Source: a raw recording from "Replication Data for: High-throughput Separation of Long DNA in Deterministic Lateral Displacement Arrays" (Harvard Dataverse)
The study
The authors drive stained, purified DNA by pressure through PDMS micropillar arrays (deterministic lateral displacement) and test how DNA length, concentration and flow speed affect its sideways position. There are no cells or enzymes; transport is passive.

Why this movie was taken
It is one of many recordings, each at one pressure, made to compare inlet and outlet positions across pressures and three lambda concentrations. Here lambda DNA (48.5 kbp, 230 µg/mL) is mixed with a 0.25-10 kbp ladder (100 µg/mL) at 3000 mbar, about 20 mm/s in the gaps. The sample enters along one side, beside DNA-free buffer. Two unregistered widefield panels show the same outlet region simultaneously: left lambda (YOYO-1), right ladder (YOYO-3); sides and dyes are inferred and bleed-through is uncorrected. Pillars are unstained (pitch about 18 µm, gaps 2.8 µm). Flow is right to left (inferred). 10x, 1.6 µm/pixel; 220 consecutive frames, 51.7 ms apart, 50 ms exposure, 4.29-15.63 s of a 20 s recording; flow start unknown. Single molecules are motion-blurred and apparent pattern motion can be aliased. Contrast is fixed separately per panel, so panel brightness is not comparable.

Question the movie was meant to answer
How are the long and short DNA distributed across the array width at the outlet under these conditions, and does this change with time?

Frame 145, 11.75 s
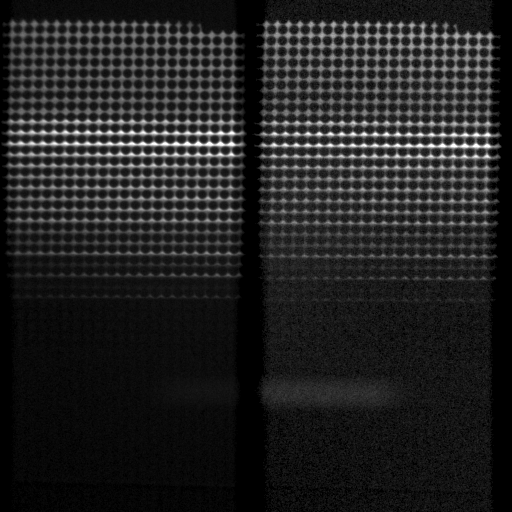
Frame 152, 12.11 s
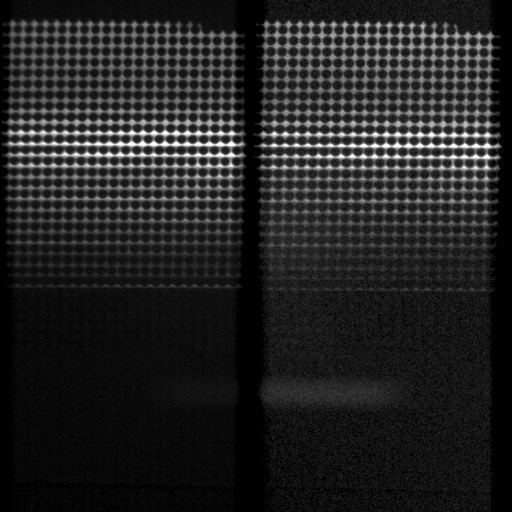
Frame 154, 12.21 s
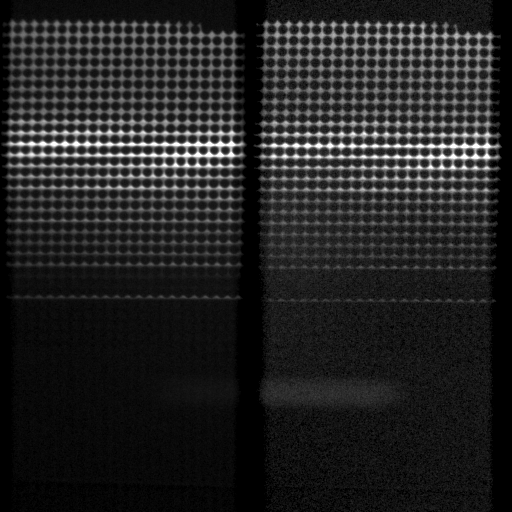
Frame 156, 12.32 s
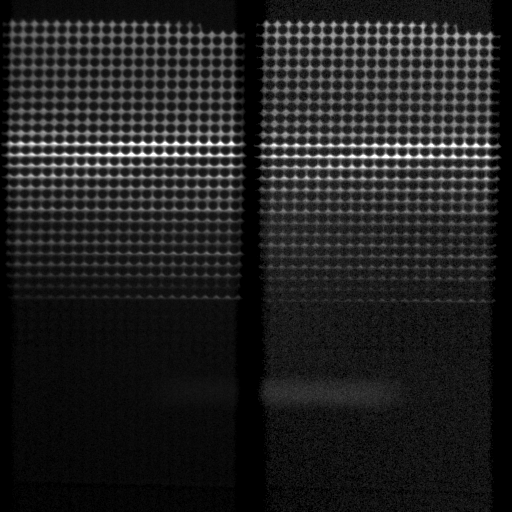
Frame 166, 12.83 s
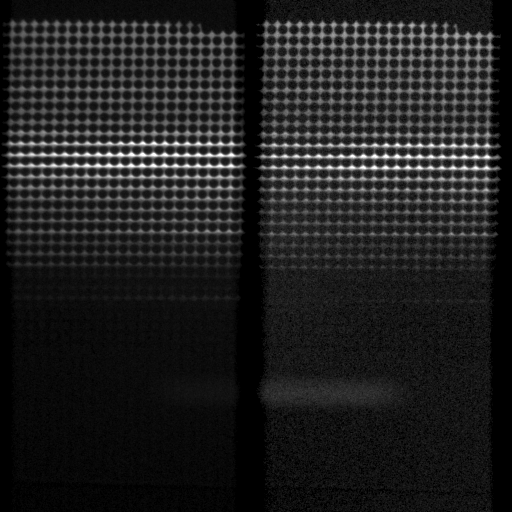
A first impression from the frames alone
Slow enriched patches may be DNA held in the spaces between successive pillars. The notes track patches at 1-2 mm/s, well below the flow. In the close-up at 12.21 s the patch is also bright in the transverse spaces between successive pillars, not only along the open lane; similar filling appears at the upstream crest at 8.48 s. A possible explanation is that DNA enters slow regions behind pillars and exchanges slowly with the fast lane, so the patch moves as a wave of filling and emptying. Elastic fluids are known to form stagnant zones near obstacles. An upstream boundary drifting slowly across the oblique array would also look slow.

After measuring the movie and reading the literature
DNA waves briefly fill spaces between pillars
In one movie of concentrated DNA pushed fast through a forest of tiny pillars, slow slanted waves of extra DNA briefly fill the narrow spaces between successive pillars, but no sign was found that the spaces hold DNA long enough, or in large enough amount, to explain why the waves are slow.

Tests that could not be run come first: no tracer beads, no sub-millisecond exposure and no second movie at 3000 mbar and 230 ug/mL. Everything below about the wave rests on one movie; its cause is inferred.

The first reader saw the bright patch at 12.21 s also light the narrow spaces between successive pillars, and proposed that DNA enters slow regions there and exchanges slowly with the fast lane, slowing the patch.

The observation holds. Spaces brighten up to 3.6-fold and empty within a few frames. A strict counter finds 12 such patches in four lanes, about six passages, and 12 of 12 move downstream. Glare is excluded as the main cause: equally bright lanes occur with largely unfilled spaces, and pillars barely change. Both lanes and spaces carry a slanted pattern moving about 1.4-2 mm/s after correcting a bias found with synthetic waves; half the frame rate agrees, and removing the main event does not change it. Lane-wide fluctuations in outer lanes move at 23-35 mm/s, near the stated flow.

The mechanism is only partly supported. Some evidence favours it: spaces trail the lanes in 8 of 8 lane-panel pairs, take about three times their usual share of light in the wave, and at 50-100 mbar keep DNA longer than the lanes. But at 3000 mbar most of the raw lag is the slant of the wave; what remains is at most about 15 ms, varies between lanes and is not clearly different from zero. The spaces forget their DNA within two frames, faster than the lanes. Slowing 20 mm/s to 1.4-2 mm/s by storage needs roughly ten times more DNA held than moving; the measured ratio is 0.42, at most about one. DNA held near floor or roof, or within lanes, is not excluded.

Against my own reading: spaces and lanes give somewhat different speeds, and the 2000 mbar movie also has six multi-space fillings, four of which do not move downstream. None of four other movies shows the coherent wave, but pressure, concentration and device run are confounded.

The best explanation is a viscoelastic DNA wave with brief filling of the pillar gaps. The source paper reports stream waves for T4 DNA and blames viscoelasticity but, in the text read, does not discuss these spaces. The nearest paper opened, PMC10893274, describes waves, stagnation zones and cycles of DNA accumulation and shedding in pillar gaps of square arrays. An earlier paper by the group could not be read. What is left as new is the setting and the evidence that storage in the gaps does not set the wave's speed.

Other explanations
1. Slow exchange between lane and slot sets the patch speed (the reader's mechanism). For: slots keep DNA longer than lanes at 50 and 100 mbar; slot lag has the expected sign in 8 of 8 lane-panel pairs; slots take a larger share of the wave excess than of the mean light. Against, at 3000 mbar: slot memory is gone after two frames; lag is at most about 15 ms; slowing 20 to 1.4-2 mm/s by storage needs about 9-13 parts held per part moving, against 0.42 measured and 0.96 at most. DNA held near floor or roof, or within lanes, is not excluded. Probability as main cause 0.1.

2. An oblique boundary moving sideways looks slow along the flow. Tilt is measured, so the axial speed is partly a phase speed; the raw slot lag of 0.4-0.8 frame is mostly tilt. As a drifting boundary with no wave: 0.12.

3. Glare or display: 0.03 (pillar control; bright lanes with unfilled slots).

4. Aliasing of a faster pattern, or artefact of removing the common part: 0.03 (half frame rate and synthetic waves).

5. DNA streams switching sideways across slots. Both adjacent lanes rise at slot filling, and the upper one then falls (1.43 to 1.21). May accompany the wave; unresolved at 10x.

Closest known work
Nearest: PMC10893274 (passages opened). Lambda DNA 400 ug/mL in a square array of round pillars. Same: device-scale waves at high speed, dark stagnation zones between pillars along the flow, 'periodic cycles of accumulation and shedding of DNA mass' in two vortices there. Differs: no DLD row shift, no ladder stream beside buffer; in the passages read, no lane-slot lag or storage budget.

PMC10603618 (passages opened): triangular pillars; waves come with abrupt DNA accumulation in vortices between pillars, likened to dead-zone washing.

PMC9611613 (source, opened): stream instability for T4; no slot detail.

PMC6368571 (abstract only): elastic waves between two obstacles.

Not read: the group's earlier round-pillar paper (ref 11 of PMC10893274, ref 19 of PMC10603618); searches did not find it. It may report wave speeds.

Left as new: the setting, and the negative test of storage as the cause of slowness.

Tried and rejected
Raw slot lag of 0.4-0.8 frame behind the lower lane: mostly tilt; synthetic delays of 0, 1, 2, 3 columns are recovered as 0.03, 0.95, 1.90, 2.93 in size. The tilt correction assumes the front is straight between lanes. A claim of a definite 5-8 ms lag was dropped after per-lane checks. Speed was first taken as 1.2-1.6 mm/s; raised to 1.4-2 after the synthetic test showed a low bias. Saturation: up to 0.28% of pixels per frame clip, so lane crests are slightly underestimated. Repeated frames: none.

Raw-data handling: smoothing and the 10x projection over depth blur lane light into slot mouths and hide vortices; 50 ms exposure smears the patch over about 4 columns. These could shrink a lag or inflate slot light, but not make slots differ between equally bright lanes. The excerpt hides flow start.

Could not be run: exposure below 1 ms, tracer beads, depth-resolved imaging, second movie at this condition.

